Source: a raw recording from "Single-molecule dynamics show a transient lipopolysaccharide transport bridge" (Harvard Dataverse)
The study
The authors film single dye-labelled subunits of the LPS transport machine (LptA to LptE) in bacteria, inferred to be live Escherichia coli. By general knowledge these proteins carry LPS from the inner to the outer membrane.

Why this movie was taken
It is one of several uninduced controls (no arabinose) in an arabinose series labelled 0, 1, 5, 15 and 30. Cells carry arabinose-inducible LptC(G153R), a mutant with disrupted binding to LptA. Yellow to white: labelled LptC, the inner-membrane-anchored subunit (tag and dye unknown). Blue: cell bodies from one inverted phase-contrast still taken about 24 s earlier and repeated in every frame, so it cannot show change and may be offset. TIRF lights only the cell side next to the coverslip. No stimulus is recorded. 150 frames, 0.10 s apart, 0 to 15.2 s, the start of a 51 s recording; a spot-rich 30.7 µm crop, 0.080 µm per pixel. Lightly smoothed, static background subtracted, fixed contrast, no bleach or drift correction. Spots can vanish by bleaching, blinking or leaving the lit zone; some may be dye on the glass.

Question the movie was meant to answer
How do single LptC molecules move in cells when the mutant LptC is not induced, as a baseline for induced cells?

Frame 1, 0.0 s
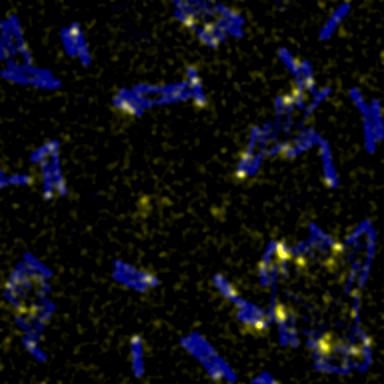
These E. coli build an outer membrane whose outer face is largely LPS, which has to be carried across the periplasm. In work elsewhere, LptB2FG uses ATP to pull LPS from the inner membrane and pass it to LptC. LptC, anchored by a single helix, hands it to LptA, whose jellyroll domains link up into a bridge to LptD/E in the outer membrane. Motion can therefore report assembly: LptC held in a bridge should be nearly immobile, tethered to the slow outer membrane, while unbridged LptC should diffuse within the inner membrane. The G153R mutant, once induced, probably competes with labelled LptC for LptB2FG without binding LptA. Here it is uninduced, though some leaky expression is possible.

At the start, labelled LptC is sparse: many rods carry one or a few compact spots, at cell ends and along their sides, and several show none in the lit zone. The brightest, sometimes elongated spots lie in the crowded cell group, probably several molecules close together, or molecules moving during the exposure. Faint patches away from cells may be dye on the glass, and spots just off a rod may reflect the older cell image. One frame cannot separate bridged from free LptC; that requires seeing which spots stay put.

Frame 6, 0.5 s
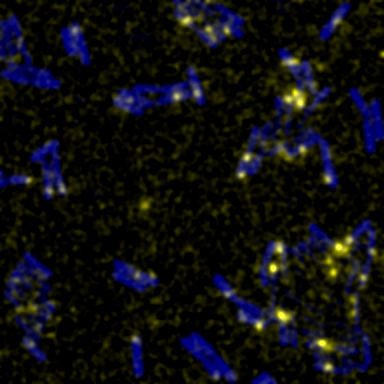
Within half a second, labelled LptC already shows mixed behaviour. Several molecules hardly move: spots at the tip of the branched cell pair beside the crowded group, at the end of the short isolated rod, and at two ends and in the upper part of the sprawling cluster stay within about a spot's width throughout. A freely diffusing inner-membrane protein would probably wander roughly half a micrometre in this time, so these are candidates for LptC held in bridges to the outer membrane. Yet TonB, another inner-membrane protein, is confined within about 0.27 µm even without ligand (PMC5147803), so little movement alone proves no bridge; a pole, or dye stuck to the glass, could also look similar.

Elsewhere the pattern rearranges. Signal at one end of the linked rods fades over about 0.3 s, while a spot appears from 0.2 s near their other end and then holds position. These are probably different molecules, one bleaching or leaving the lit zone, another entering or unblinking. In the crowded group, neighbouring spots brighten, separate and merge between frames, which fits mobile LptC but also overlapping, blinking molecules.

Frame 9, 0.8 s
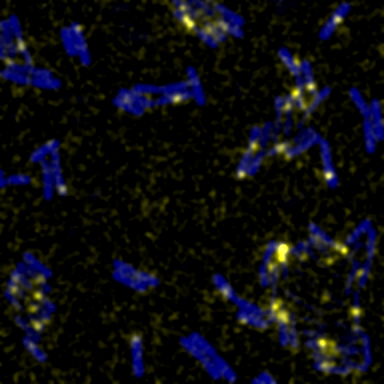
Labelled LptC now separates further into long-lived, nearly fixed molecules and short-lived or mobile ones. The spot at the tip of the short isolated rod and the one at the sprawling cluster's left-hand end have held position for 0.8 s, making them better candidates for LptC held in bridges, though polar confinement or stuck dye remains possible.

The previous note's stationary spot at the branched pair's tip slides about half a micrometre and dims by 0.7 s, which weakens its case for tethering. In that same frame another signal is bright more than a micrometre away, so these are two molecules rather than one that jumped.

In the sprawling cluster's centre, a bright clump resolves into separate spots by 0.7 s. One of them has kept within about 0.1 µm of its place since the first frame, while the others shift, so held and mobile LptC had overlapped there. In the crowded group, one spot dims sharply in place at 0.8 s, which suggests bleaching or blinking rather than escape, while its neighbour brightens and elongates, probably as more molecules overlap there.

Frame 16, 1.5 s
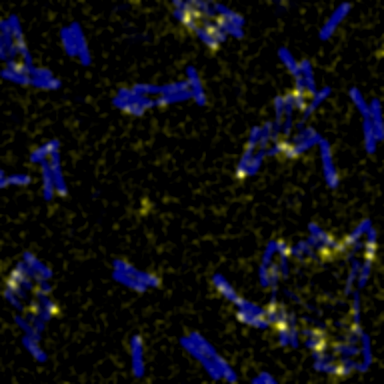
Labelled LptC continues to split into held and changing populations, and the held group shrinks. The molecule at the left-hand end of the sprawling cluster has now kept its place for 1.5 s, as has one in that cluster's upper part. Freely diffusing inner-membrane LptC could have explored much of a cell in that time, so both remain good bridge candidates, though stuck dye or confinement is not excluded. The short isolated rod's tip signal also stays put, but dims.

The linked rods' apparently fixed molecule lets go instead: after holding near one site until 0.9 s, its signal shifts about 1 µm along the shaft by 1.3 s and then fades. Release into free diffusion would look like this, though one molecule may have replaced another. The signal near the end of the cluster's right-hand arm fades by 1.2 s, as bleaching or blinking would do.

In the crowded group, the brightest clump persists to 1.3 s, then resolves into two weaker spots, probably several LptC molecules separating while some go dark. Two spots brighten on the group's far arm by 1.5 s, probably newly visible molecules.

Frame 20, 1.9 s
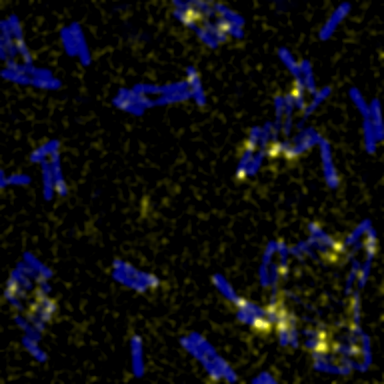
Labelled LptC still falls into held and mobile molecules, now with clearer examples of each. The molecule at the left-hand end of the sprawling cluster has stayed put for 1.9 s, strengthening it as a candidate for LptC tethered through a bridge, though stuck dye or polar confinement could still explain it. Another, in that cluster's upper part, has kept within about 0.1 µm just as long, while its close neighbour disappears; it is not at a cell end, so polar confinement fits it less well.

In the crowded group's upper part, two spots shift gradually. One moves about half a micrometre in 0.4 s. The other, streaked at 1.8 s, seems to move about 1 µm along its rod from 1.7 to 1.9 s. Both fit inner-membrane diffusion, if each is one molecule.

At the right-hand arm's tip, where LptC faded earlier, signal flashes at 1.6 s and is almost gone by 1.7 s. This favours blinking over bleaching, unless another molecule passed through. The strong pair in the group's left part at 1.9 s probably reflects several molecules gathering or becoming visible, not bridge assembly.

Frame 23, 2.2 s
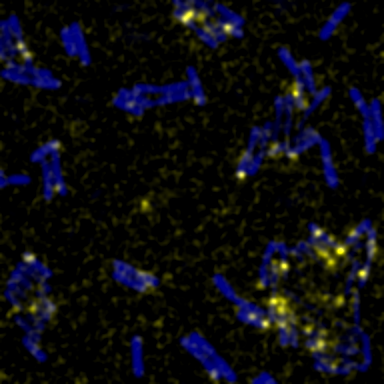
Labelled LptC again splits into held and mobile molecules, and the crowded group now supplies clearer held ones. On its right-hand rods, a molecule stays within about 0.2 µm from 1.9 to 2.2 s while neighbouring signals come and go. Free inner-membrane LptC would probably wander farther, so this is a new bridge candidate, though still a brief one. The long-held molecule at the sprawling cluster's left-hand end remains in place.

The group's strong left-hand pair lasts only to 1.9 s: one spot then stays nearly fixed and dims while its partner is lost. That fits a transient overlap of separate molecules, not a lasting assembly. On the group's top rod, signal shifts gradually by about 0.5 µm along the cell, suggesting membrane diffusion.

A weak off-cell spot, probably dye on the glass, also holds position throughout, showing that immobility alone cannot identify a bridge.

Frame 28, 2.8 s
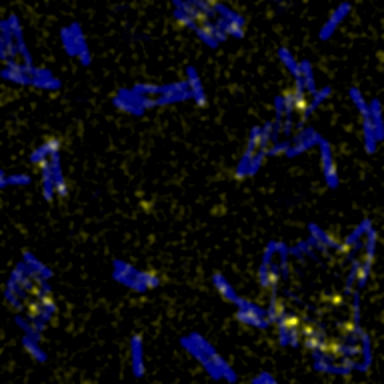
Labelled LptC shows more molecules ending long stays in place, so the dwell we can measure is often cut short by the dye rather than by biology. The molecule at the sprawling cluster's left-hand end holds until 2.7 s, then drops to a faint remnant at the same site; dimming in place fits blinking, bleaching or tilting out of the lit zone better than bridge release. In the crowded group's upper part, another stays fixed through 2.4 s and is gone by 2.6 s without a visible path. The off-cell spot also fades and returns in place, which supports dye behaviour as a cause.

The right-hand rod's molecule has now held for about 0.9 s, so it is a stronger bridge candidate. In the sprawling cluster's upper part, the molecule held since the first frame is lost after 2.4 s, while another, about 1 µm away, holds from 2.3 s. Both are visible at 2.3 s, so they are two molecules, not one hopping. Similarly, on the group's arched rods, signal fades on one limb as it appears on the other.

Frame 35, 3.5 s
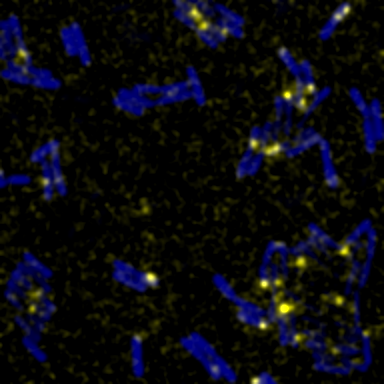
Some labelled LptC signal returns near sites where it had been lost. At the sprawling cluster's left-hand end, signal regains strength around 3.0 to 3.3 s, then fades by 3.5 s. Earlier this site was steady to within about 0.1 µm; the returning signal wanders over 0.3 to 0.5 µm. A mobile LptC visiting the same pole, or the old molecule now loosened, fits this better than one tethered molecule blinking.

New held molecules also appear. One in the cluster's upper part keeps its place from 2.9 s, as does one in the crowded group's upper interior, which lights up in place and then dims. Cell bodies are poorly resolved there, so stuck dye remains possible for the latter.

Mobile LptC is clearer too: on the cluster's right-hand arm, signal shifts gradually, nearly 1 µm toward the pole, as expected for inner-membrane diffusion. On the crowded group's left side, a clump splits into two, blurs at 3.1 s, then gives way to a compact spot nearby that brightens to 3.5 s, probably overlapping or newly visible molecules rather than demonstrated assembly.

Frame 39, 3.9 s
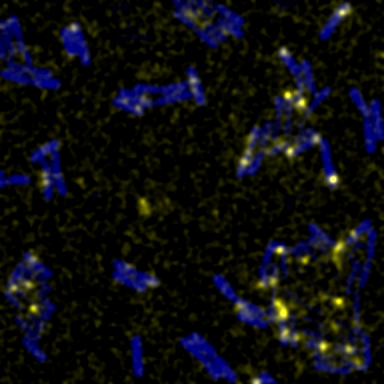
Labelled LptC is again partly held and partly mobile. At the tip of the sprawling cluster's right-hand arm, signal strengthens almost in place and stays compact at 3.8 and 3.9 s. A molecule slowing or being caught at the pole would sharpen this way, but molecules gathering there or deeper entry into the lit zone would look similar, so bridge formation is only a guess. In that cluster's upper part, two molecules about 1.4 µm apart keep their places throughout this interval. One has now held for about 1 s and the other for about 1.5 s, so both are strengthening bridge candidates.

In the crowded group, the left-hand compact spot holds to 3.7 s, then becomes a double or elongated signal, probably because molecules separate or another lights up beside it. One newly visible molecule stays on the arch from 3.6 s.

At the end of the short, broad cell pair, LptC signal dims over several frames without a visible path. Single dyes usually bleach abruptly, so several molecules, or gradual exit from the lit zone, seem more likely.

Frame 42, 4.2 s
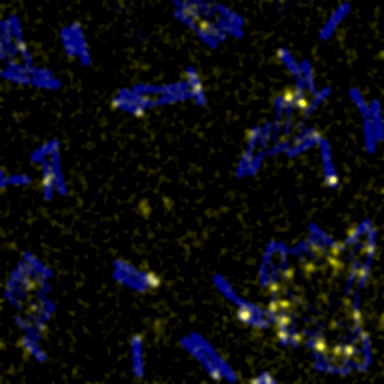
Labelled LptC keeps trading between held and mobile or dark states. The clearest change is in the branched pair beside the crowded group: an elongated signal at 4.0 s brightens and by 4.2 s becomes a compact spot, its peak shifted about half a micrometre. A mobile molecule slowing, or two overlapping, would do this; one frame cannot show capture into a bridge.

Three spots stay put: the sprawling cluster's upper pair, now held for about 1.3 and 1.8 s, and the right-hand arm's tip. This strengthens them as bridge candidates. The arch molecule is lost by 4.1 s, and so by 4.2 s is the tip signal on the isolated rod above the sprawling cluster, both without visible paths, as dye loss would produce.

The crowded group's left-hand double signal separates into distinct spots, supporting overlap of separate molecules. At the short, broad pair's end, signal recovers from 4.0 s, so the earlier dimming there was probably not permanent bleaching, unless a new molecule arrived.

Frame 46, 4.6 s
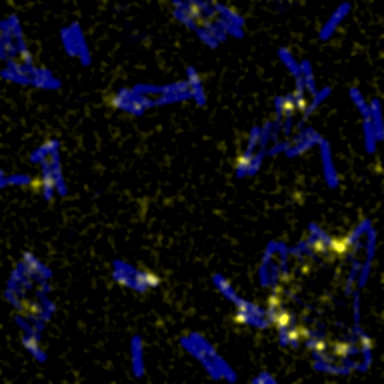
Labelled LptC still mixes held and mobile molecules, and this interval tests several earlier candidates. In the sprawling cluster's upper pair, one molecule stays fixed, but its partner shifts gradually by about 0.6 µm, so the partner is now a weaker bridge candidate: slow or briefly confined membrane diffusion would explain it, as would release after its stay of more than a second. The right-hand arm's tip signal fades over about 0.3 s in place, more like several molecules or exit from the lit zone than one dye bleaching.

On the branched pair, the compact spot spreads and splits at 4.3 s, arguing against lasting capture there. Along the crowded group's lower edge, one molecule holds within about 0.1 µm throughout, a good though brief bridge candidate, while two neighbouring spots merge and then dim. On the upper rods, an elongated signal appears at 4.4 s, then compacts and brightens, probably through overlap of several molecules.

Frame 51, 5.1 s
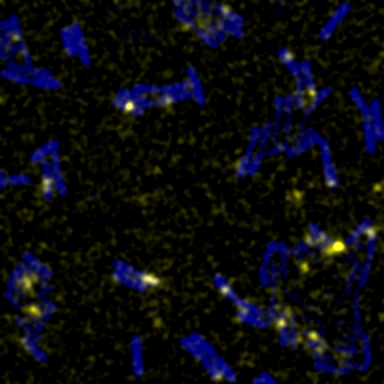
Labelled LptC in this interval shows that bright signals are often several molecules, and that more long stays end. On the crowded group's upper rods, the strong spot holds overall but resolves by 4.9 s into two maxima about 0.8 µm apart, then merges again. Its neighbour shifts about 0.9 µm along the rod and weakens, fitting inner-membrane diffusion. The bright left-hand spot likewise resolves into two at 5.0 s.

The lower-edge molecule stays fixed to 5.0 s, then goes dark in place by 5.1 s, as bleaching or blinking would do; bridge release with rapid escape is less likely. Both members of the sprawling cluster's upper pair are lost by 4.9 s without clear paths. On that cluster's left-hand arm, signal has returned, but about 1 µm from the molecule first held at its end, and it fades after 4.8 s; this is probably another LptC, not the old one blinking.

On the hooked cells, LptC keeps one position throughout, and has done so since about 3.4 s. A stay of 1.7 s makes it a good bridge candidate, though its brightness flickers.

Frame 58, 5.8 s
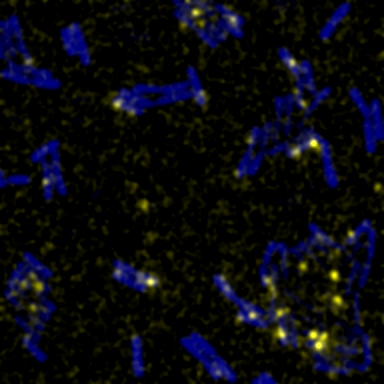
Labelled LptC again switches between held, mobile and dark states, most clearly in the crowded group. On its upper rods the strong spot becomes compact and stays put to 5.3 s, then broadens; signal reappears about 1 µm along the rods at 5.6 s and is almost gone by 5.8 s. Both positions are lit at 5.4 and 5.5 s, so several molecules separating and going dark fit better than one bridge breaking.

In the interior, one LptC molecule holds within about 0.2 µm from 5.5 s. A neighbour fades, then returns to its site, as a blinking, tethered molecule would. Both are bridge candidates, but cell bodies are poorly resolved there, so stuck dye remains possible. A left-hand spot instead slides about 0.9 µm along its rod in 0.6 s, in steady steps, as ordinary inner-membrane diffusion would allow.

At the sprawling cluster's left-hand end, LptC brightens at 5.2 to 5.3 s and fades again, but about half a micrometre from the site held at the start, so a mobile LptC near the pole is likelier than the first molecule blinking. Two new spots hold on its right-hand shoulder from 5.6 s. The hooked cells' candidate stays nearly in place, flickering but not clearly dimming.

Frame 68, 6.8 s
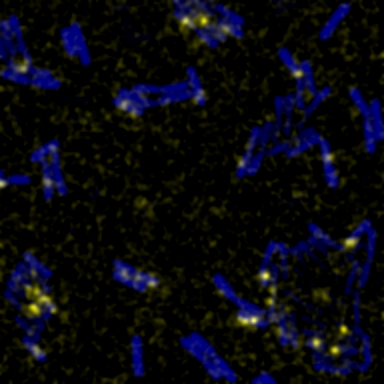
Labelled LptC mostly goes dark from held positions in this interval, which limits how long any bridge candidate can be followed. In the crowded group's interior, three fixed molecules vanish in turn without a visible path: one after 6.0 s, its neighbour after 6.1 s after dimming, and a third after 6.5 s. An off-cell spot, probably dye on the glass, is lost after 6.0 s in the same way, so dye loss explains this better than bridge release, though stuck dye remains possible here. The bright signal at the linked rods' left-hand pole holds until about 6.1 s, then is lost.

On the sprawling cluster's shoulder, one molecule stays put to about 6.5 s while its partner is gone by 6.0 s. On the upper arm, signal seems to pass nearly 1 µm along the rod, but both positions are lit at 6.2 and 6.4 s, so this is probably one LptC replacing another in view. The hooked cells' candidate persists at its site through 6.8 s with similar brightness, more than 3 s in all, strengthening its case for tethering. A dimmer molecule on the linked rods' crosspiece also keeps within about 0.1 µm from 5.8 s. New signal holds on the crowded group's left-hand arch from 6.5 s.

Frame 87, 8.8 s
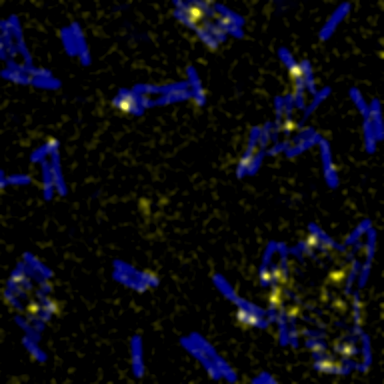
Labelled LptC still mixes held and transient molecules, and one long stay ends in movement. On the hooked cells, signal that had kept its place for more than 3 s shifts about 0.7 µm along the rod between 6.8 and 7.2 s; release into the membrane would look like this, though a second molecule could have taken over. On the crowded group's right-hand rod, a molecule stays within about 0.2 µm from 7.1 to 8.5 s, less than free inner-membrane diffusion would usually allow, and has nearly faded by 8.8 s. Another on the group's left side holds within about 0.1 µm from 8.1 to 8.8 s.

The left-hand arch signal dims by 7.8 s and recovers near its site by 8.5 s, fitting a blinking tethered molecule or repeat visits. Linked-rod pole signal likewise returns, so its earlier loss need not have been bleaching, unless another LptC arrived. The crosspiece molecule is lost after 7.7 s, ending nearly 2 s in place.

On the sprawling cluster's upper arm, LptC stays within about 0.3 µm, dims at 8.2 s, then brightens sharply, probably as another molecule lights up there. An intense interior spot appears only at 7.4 to 7.5 s, probably overlapping molecules or briefly adsorbed dye rather than a lasting assembly.

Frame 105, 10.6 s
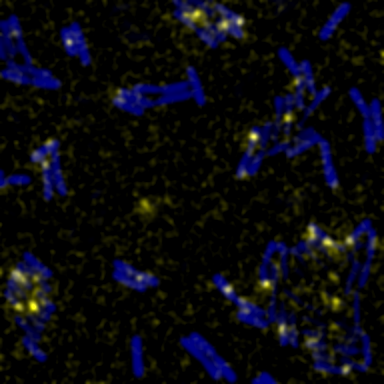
Labelled LptC repeatedly goes dark and returns at fixed sites in this interval, so blinking probably interrupts many long stays. In the crowded group's left interior, one spot is bright at 9.1 s, absent at 9.4 s and bright again at 9.7 s within about 0.1 µm. Two molecules visiting so precise a site are less likely than one fixed molecule, though stuck dye remains possible.

On the group's right-hand rod, LptC holds within about 0.3 µm from 9.4 to 10.3 s. On the branched pair, one of two spots stays put while dimming from 9.4 s, and is lost by 10.6 s. Both are bridge candidates. New signal near that pair's far pole, about 3 µm away, is probably another molecule.

Mobile LptC appears on the sprawling cluster's right-hand arm, where signal shifts nearly 1 µm to the tip by 9.4 s, fitting membrane diffusion. On its left-hand arm, new signal stays within about 0.4 µm from 10.0 s, perhaps tethered.

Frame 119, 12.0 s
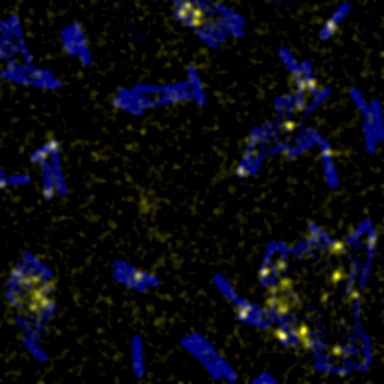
Labelled LptC again shows held and mobile molecules, with a clear held one on a well-separated cell. In the isolated rod above the sprawling cluster, a molecule lights up by 11.0 s and stays within about 0.3 µm, and within about 0.1 µm from 11.5 to 12.0 s. No approach along the cell is seen, so this is a good bridge candidate that was probably already in place when its dye came on, rather than a capture.

On the branched pair, LptC stays within about 0.4 µm on the broad end from 11.1 s, and another keeps near one place on the crowded group's lower left edge over the same time. Both moved little for free membrane diffusion, so they are weaker bridge candidates.

On the sprawling cluster's left-hand arm, LptC drifts about 0.4 µm and is lost after 11.0 s. Signal then appears about 0.7 µm away at 11.3 s, passes close to the old site at 11.5 s and is lost again; a mobile molecule passing through fits this better than a tethered one blinking. The crowded group's interior spot holds from 11.3 to 11.8 s, then gives way to several weaker ones, probably different molecules becoming visible.

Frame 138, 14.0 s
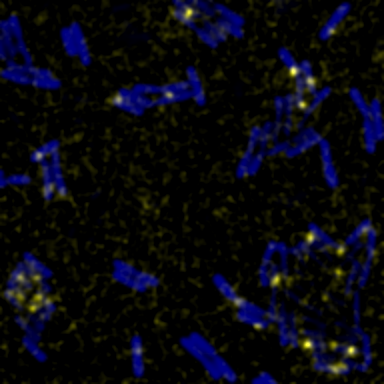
Labelled LptC keeps occupying a few sites while most others turn over, and two well-separated cells show a stay beside a shift. On the short isolated rod, LptC holds at the tip within about 0.1 µm from 12.5 to 13.2 s, then moves about 1 µm down the rod by 14.0 s. Release from a bridge into the membrane would look like this, but so would a pause at the pole. On the linked rods' shaft, signal shifts about half a micrometre by 12.8 s, is unclear at 13.1 s, then stays within about 0.1 µm from 13.2 to 14.0 s, so a molecule may have come to rest, or a second one lit up. Their left-hand pole brightens again at 13.4 s.

In the isolated rod above the sprawling cluster, the held molecule shifts about 0.3 µm after 12.5 s, is dark at 12.9 s, shines again nearby at 13.0 s and is lost after 13.1 s; dye blinking thus interrupts even a stay of about 2 s. On the branched pair, LptC shifts about half a micrometre by 12.6 s, holds to 13.2 s and is lost, weakening its case for firm tethering.

In the crowded group's interior, signal dims and recovers within about 0.5 µm. A spot in the gap beside the sprawling cluster's rods keeps within 0.1 µm from 12.2 to 13.5 s, so stuck dye can imitate a held molecule.

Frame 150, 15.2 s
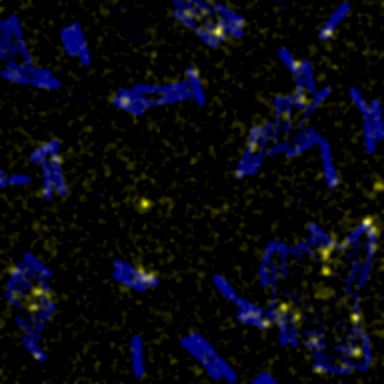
Labelled LptC ends the clip as it began, with molecules that stay put beside others that move or go dark. The best test is off the cells: a spot brightens at a previously faint glass site by 14.6 s and stays immobile to 15.2 s, dimming only slightly. Stuck dye can thus imitate a tethered molecule.

On the linked rods, the shaft molecule stays put to 14.2 s, shifts about 0.5 µm and is lost after 14.6 s. Signal on the crosspiece, 3 µm away, is already visible at 14.5 s, so it is another molecule. The sprawling cluster's left-hand end is occupied from 14.4 to 15.1 s, but the signal wanders over about half a micrometre. That fits mobile LptC visiting or lingering at this pole better than one tethered molecule.

In the crowded group's interior, one spot holds within 0.1 µm from 14.5 to 14.9 s, then two replace it, probably separate molecules. On the branched pair, signal appears at 14.9 s about 1.5 µm nearer the group than in the frame before, too far for one diffusing molecule, so probably another lit up.

The uninduced baseline therefore looks mixed, but bridged fractions and true dwell times need tracking with blinking and bleaching accounted for.

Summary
E. coli must carry LPS from the inner to the outer membrane. In work elsewhere, LptB2FG passes LPS to LptC, which hands it to an LptA bridge leading to LptD/E (PMC9972910). Bridged LptC should be nearly immobile, and free LptC should diffuse in the inner membrane.

Throughout 0 to 15.2 s, labelled LptC showed both behaviours, and typical frame-to-frame movement did not change steadily. Visible spots fell by about a third, as bleaching would produce. Some molecules stayed put within about 0.1 to 0.2 µm: at the sprawling cluster's left-hand end to 2.7 s and in its upper part to 2.4 s, on the hooked cells from 3.4 to 6.8 s with flicker, on the linked rods' crosspiece from 5.8 to 7.7 s, and on the crowded group's right-hand rod from 7.1 to 8.5 s. Others apparently moved 0.5 to 1 µm along cells, for example around 1.7 to 1.9 s, 3 s and 5.2 to 5.8 s. Many signals went dark without a path. Some returned to the same site, as blinking dye would; others returned 0.3 to 1 µm away, so were probably mobile or different molecules.

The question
The movie answers it largely. Without induction, LptC motion is mixed. Among signals that could be tracked for about a second, roughly a quarter (27%) had a stretch of that length with a spread below 0.1 µm. The same measure gave 33 to 37% in three other uninduced movies and 12 to 14% in two movies at dose 30, and the difference survived when crowded spots were excluded. That is the direction expected if the mutant displaces LptC from bridges, but it rests on few movies and does not show bridging. Diffusion rates and true dwell times remain uncertain, because dyes go dark, spots overlap and fast molecules blur. Immobility has other causes: off-cell dye held still too (2.2, 12.2 to 13.5, 14.6 to 15.2 s), and one spot in the cell cluster at the left-hand edge stayed fixed for all 15.2 s, probably stuck material. TonB, another inner-membrane protein, is confined to about 0.27 µm without ligand (PMC5147803).

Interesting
First, LptC repeatedly occupies certain cell ends. The end of the short, broad pair carries strong signal for most of 2.3 to 6.3 s and again near 13.5 and 14.5 to 15.2 s, and the linked rods' left-hand pole lights repeatedly. At the sprawling cluster's left-hand end, later signals wander over about half a micrometre, which looks like visits rather than one fixed molecule. Poles might retain bridges or merely confine LptC; curved membrane also projects more signal. Confidence is low to moderate. Compare position maps with a freely diffusing single-helix control and with labelled LptD.

Second, several stays end in movement rather than darkness. Signal shifts 0.7 to 1 µm along the cell after holding on the linked rods' shaft (0.9 to 1.3 s), on the hooked cells (6.8 to 7.2 s) and at the short isolated rod's tip (13.2 to 14.0 s). This could be LptC released from a bridge, or a pause ending, or a second molecule. Confidence is low. Track sparsely labelled cells with a longer-lived dye, and ask whether LptA depletion removes such stays.

Third, cells differ: the rods at the right-hand edge show no detectable LptC spot in any frame, while the crowded group stays rich. Expression, labelling or contact with the glass could differ. The difference is clear, its cause unknown. Measure total LptC per cell with wide-field imaging and a membrane marker.

